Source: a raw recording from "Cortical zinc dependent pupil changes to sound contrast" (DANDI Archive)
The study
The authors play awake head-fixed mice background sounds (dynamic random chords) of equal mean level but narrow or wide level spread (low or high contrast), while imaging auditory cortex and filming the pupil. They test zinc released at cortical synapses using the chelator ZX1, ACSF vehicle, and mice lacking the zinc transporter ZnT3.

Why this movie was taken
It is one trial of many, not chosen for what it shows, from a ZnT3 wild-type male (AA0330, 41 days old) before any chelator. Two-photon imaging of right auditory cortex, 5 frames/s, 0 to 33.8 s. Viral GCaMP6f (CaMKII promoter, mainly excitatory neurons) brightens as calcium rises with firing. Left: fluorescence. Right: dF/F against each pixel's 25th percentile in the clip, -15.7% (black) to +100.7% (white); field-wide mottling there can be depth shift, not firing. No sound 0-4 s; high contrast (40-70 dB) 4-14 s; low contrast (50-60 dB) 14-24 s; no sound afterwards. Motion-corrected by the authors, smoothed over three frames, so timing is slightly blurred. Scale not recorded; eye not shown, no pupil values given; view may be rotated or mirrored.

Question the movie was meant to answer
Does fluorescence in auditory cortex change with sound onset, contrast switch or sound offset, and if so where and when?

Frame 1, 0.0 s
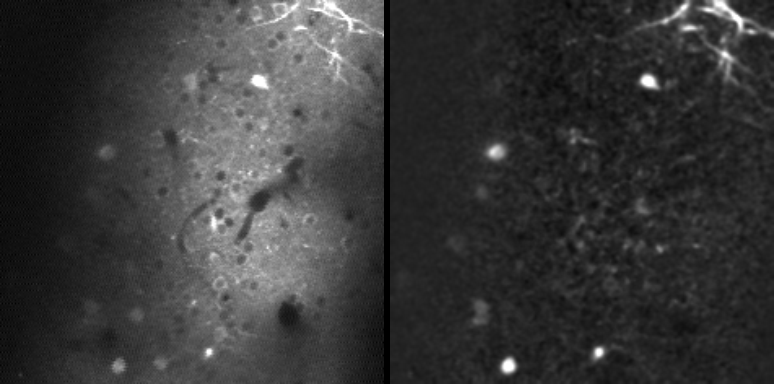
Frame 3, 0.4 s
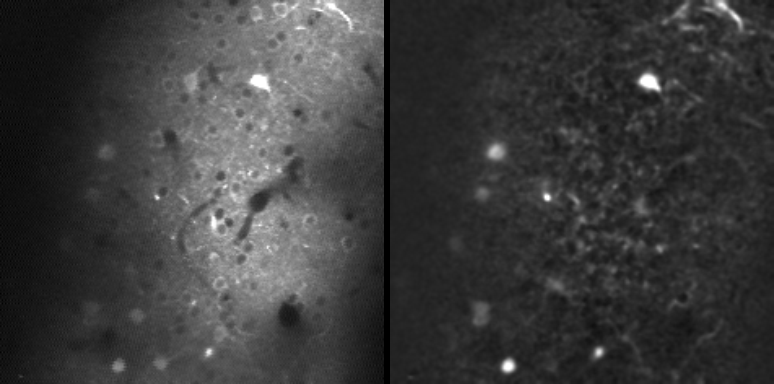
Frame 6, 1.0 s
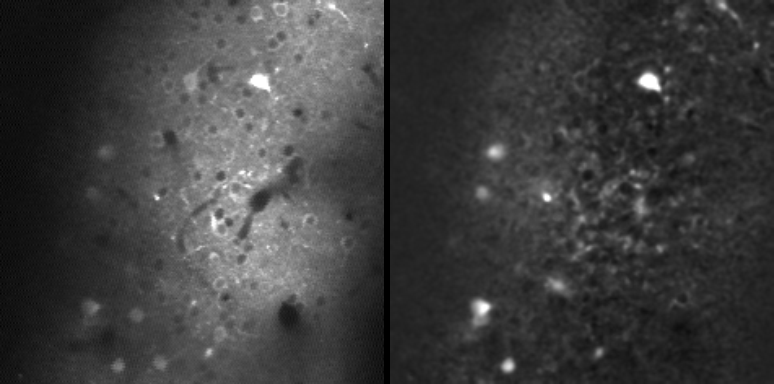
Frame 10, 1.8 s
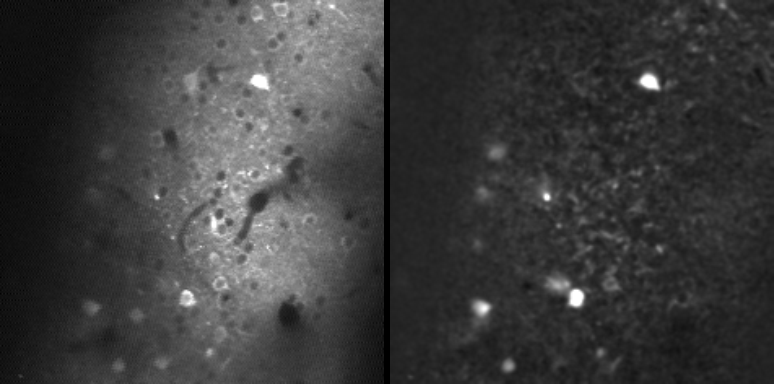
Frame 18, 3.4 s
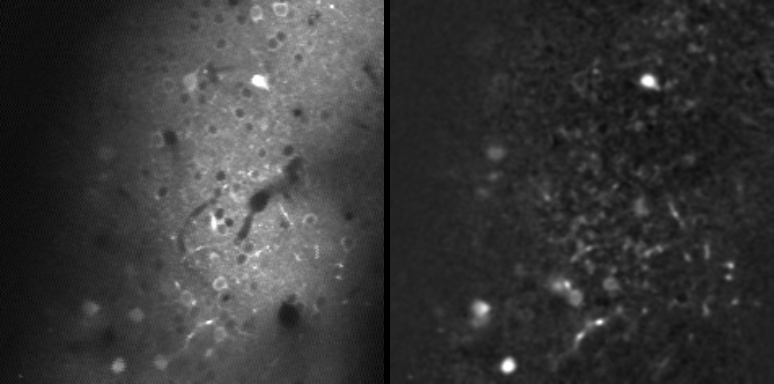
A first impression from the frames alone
Depth displacement may reveal the hidden parent soma of the upper-right arbor. Frames: the arbor at 0.0 and 26.0 s has no soma in the usual plane. Its branches converge near the upper edge, and the thick segment there fades last (26.6 s). When the tissue is displaced, a bright soma appears at nearly the same place, brightest around 9.2 s. Established: proximal dendrites are thick and clear calcium more slowly. Inference: this cell lies just above or below the plane and sends the arbor into it, so accidental brain motion links an orphan dendrite to its cell body. The notes treated soma and arbor separately.

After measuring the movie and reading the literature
Brain movement may expose one dendrite's cell body
In one recording, what looked like one glowing nerve-cell tree is two overlapping sets of branches that once lit up about 1.4 seconds apart, and when the brain shifted in depth a bright dot at the end of one thick branch swelled into what is probably, but not provenly, that branch's cell body.

What is missing comes first. Only a z-stack, cell tracing, or the other trials of this field could prove parentage, and none is available here. The case is one arbor, one candidate body and one depth excursion; 0 of 3 other movies show the pairing, and only 1 of them moved comparably.

A neuron's branches often cross an imaging plane while its body lies above or below. The first reader proposed that a depth shift exposes the body of the upper-right arbor. Part of that holds.

The arbor is not one unit. After 24 s one set (A) peaks at 24.6-24.8 s and a second (B) at 26.0-26.2 s. At the clip start both glow together, so the separation rests on one of two events, and there the spot correlates with A as well (0.86).

B's thick segment ends at a small bright spot, visible even when branches are dark. It brightened with B in 2 of 2 events, and in the one separable event rose 16-44 units at A's peak against 371-387 at B's. Thick segment and spot fade more slowly than B's thin branches, as published for soma versus dendrite.

During 6.6-12 s the tissue moves in depth. The spot swells in place and shrinks back, tracking the image change (Spearman 0.97; 0.74 frame to frame). Of 27 small resting spots, it alone grows strongly in both area and peak; growth in area alone is not unique. Saturation exaggerates the size, but below-saturation area still rises from 11-14 to 118-134 pixels, and the centroid holds within about 1.5 pixels. This is mainly depth; extra firing is not excluded, since B's branches were then out of view.

Seen: spot, trunk end, shared timing, growth with depth. Untested: that the blob is a soma, that B's pieces are one cell, that A is another. Size is near a clear soma by one measure (137 against 134), smaller by another (97 against 125 and 177), and the border clips it. A fat trunk is the main rival. I put B's parent soma at about 0.7 and one soma for the whole arbor at about 0.12.

Processing: three-frame smoothing blurs time but cannot create a seven-frame gap; authors' rigid correction and cropping cannot enlarge one spot of 27; cropping does hide part of the blob.

The nearest opened paper, PMC6974354, groups branches of traced neurons by activity. Axial motion as nuisance and orphan dendrites are known. What remains is one suggestive instance. The source paper could not be read; the record does not mention it.

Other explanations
(1) Thick vertical trunk or branch point, not a soma. For: no dark nucleus, clipped by the border, smaller than 2 clear somata by half-max. Against: round, near soma size by another measure, largest at the largest shift. About 0.2.
(2) Unrelated soma stacked over the trunk end. For: possible in dense tissue; 5 large blobs in the displaced image. Against: in-place continuity; chance within 4 px about 0.3%, 6 px 0.7% (site chosen afterwards). About 0.07.
(3) The cell fired at 6.6-12 s rather than moved into focus. Against: growth follows image change in fine detail while dark nuclei and vessels change. B's darkness then is NOT evidence against firing, because those branches were out of plane. Added firing cannot be excluded; as the main cause about 0.05.
(4) A and B belong to one neuron with local dendritic events. For: both bright at clip start, in 1 of 2 events inseparable; a shared stub region. Against: A peaked with almost no spot signal, then B without A; rare in print. About 0.15-0.2.
(5) Saturation, smoothing, or registration artefact. Saturation exaggerates size but fixed-threshold growth remains; 26 of 27 comparable spots processed the same way do not show it. Below 0.03.

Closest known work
Nearest: PMC6974354 (passages opened). Semi-simultaneous GCaMP6s imaging of soma, trunk and tuft in layer 5 neurons, awake mouse V1: same-neuron branches highly correlated, branch-specific events rare, soma slower than dendrites. Same: grouping branches by shared activity, slower thick compartments. Differs: neurons were reconstructed and planes chosen; here the depth change is accidental and n=1.
PMC6821494 (passages opened): arbors with soma, reference volume, 3D motion correction; most dendritic transients coincide with global events. Differs: planned tracing.
PMC10153397 (passages opened): many distal dendrites connect to somata outside the focal plane, resolvable only with multi-planar imaging; assignment left for future work. Same problem, no use of motion.
PMC7318612 (passages opened): z shifts of several microns change ROI intensity; measured and corrected. Same motion, treated as nuisance.
Left as new: only this single instance of using accidental motion to suggest a dendrite's parent.

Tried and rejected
One-arbor reading: rejected, two activity groups. Area by low fixed threshold: merges with touching branches; replaced by half-max, then rechecked with a higher fixed threshold because of saturation. A check's 'A within 5 px': withdrawn, A-only pixels are 11 px away. Using B's darkness at 6.6-12 s as evidence against firing: withdrawn, branches were out of plane (thick-segment pixels fell by 100). Growing spots in AA0339 as replication: rejected by eye. First registration attempt failed. Soma size at (282,243) not measurable. Direction of shift and size in microns not determinable. A's rise at sound offset (24.0-24.2 s): one trial, not pursued.

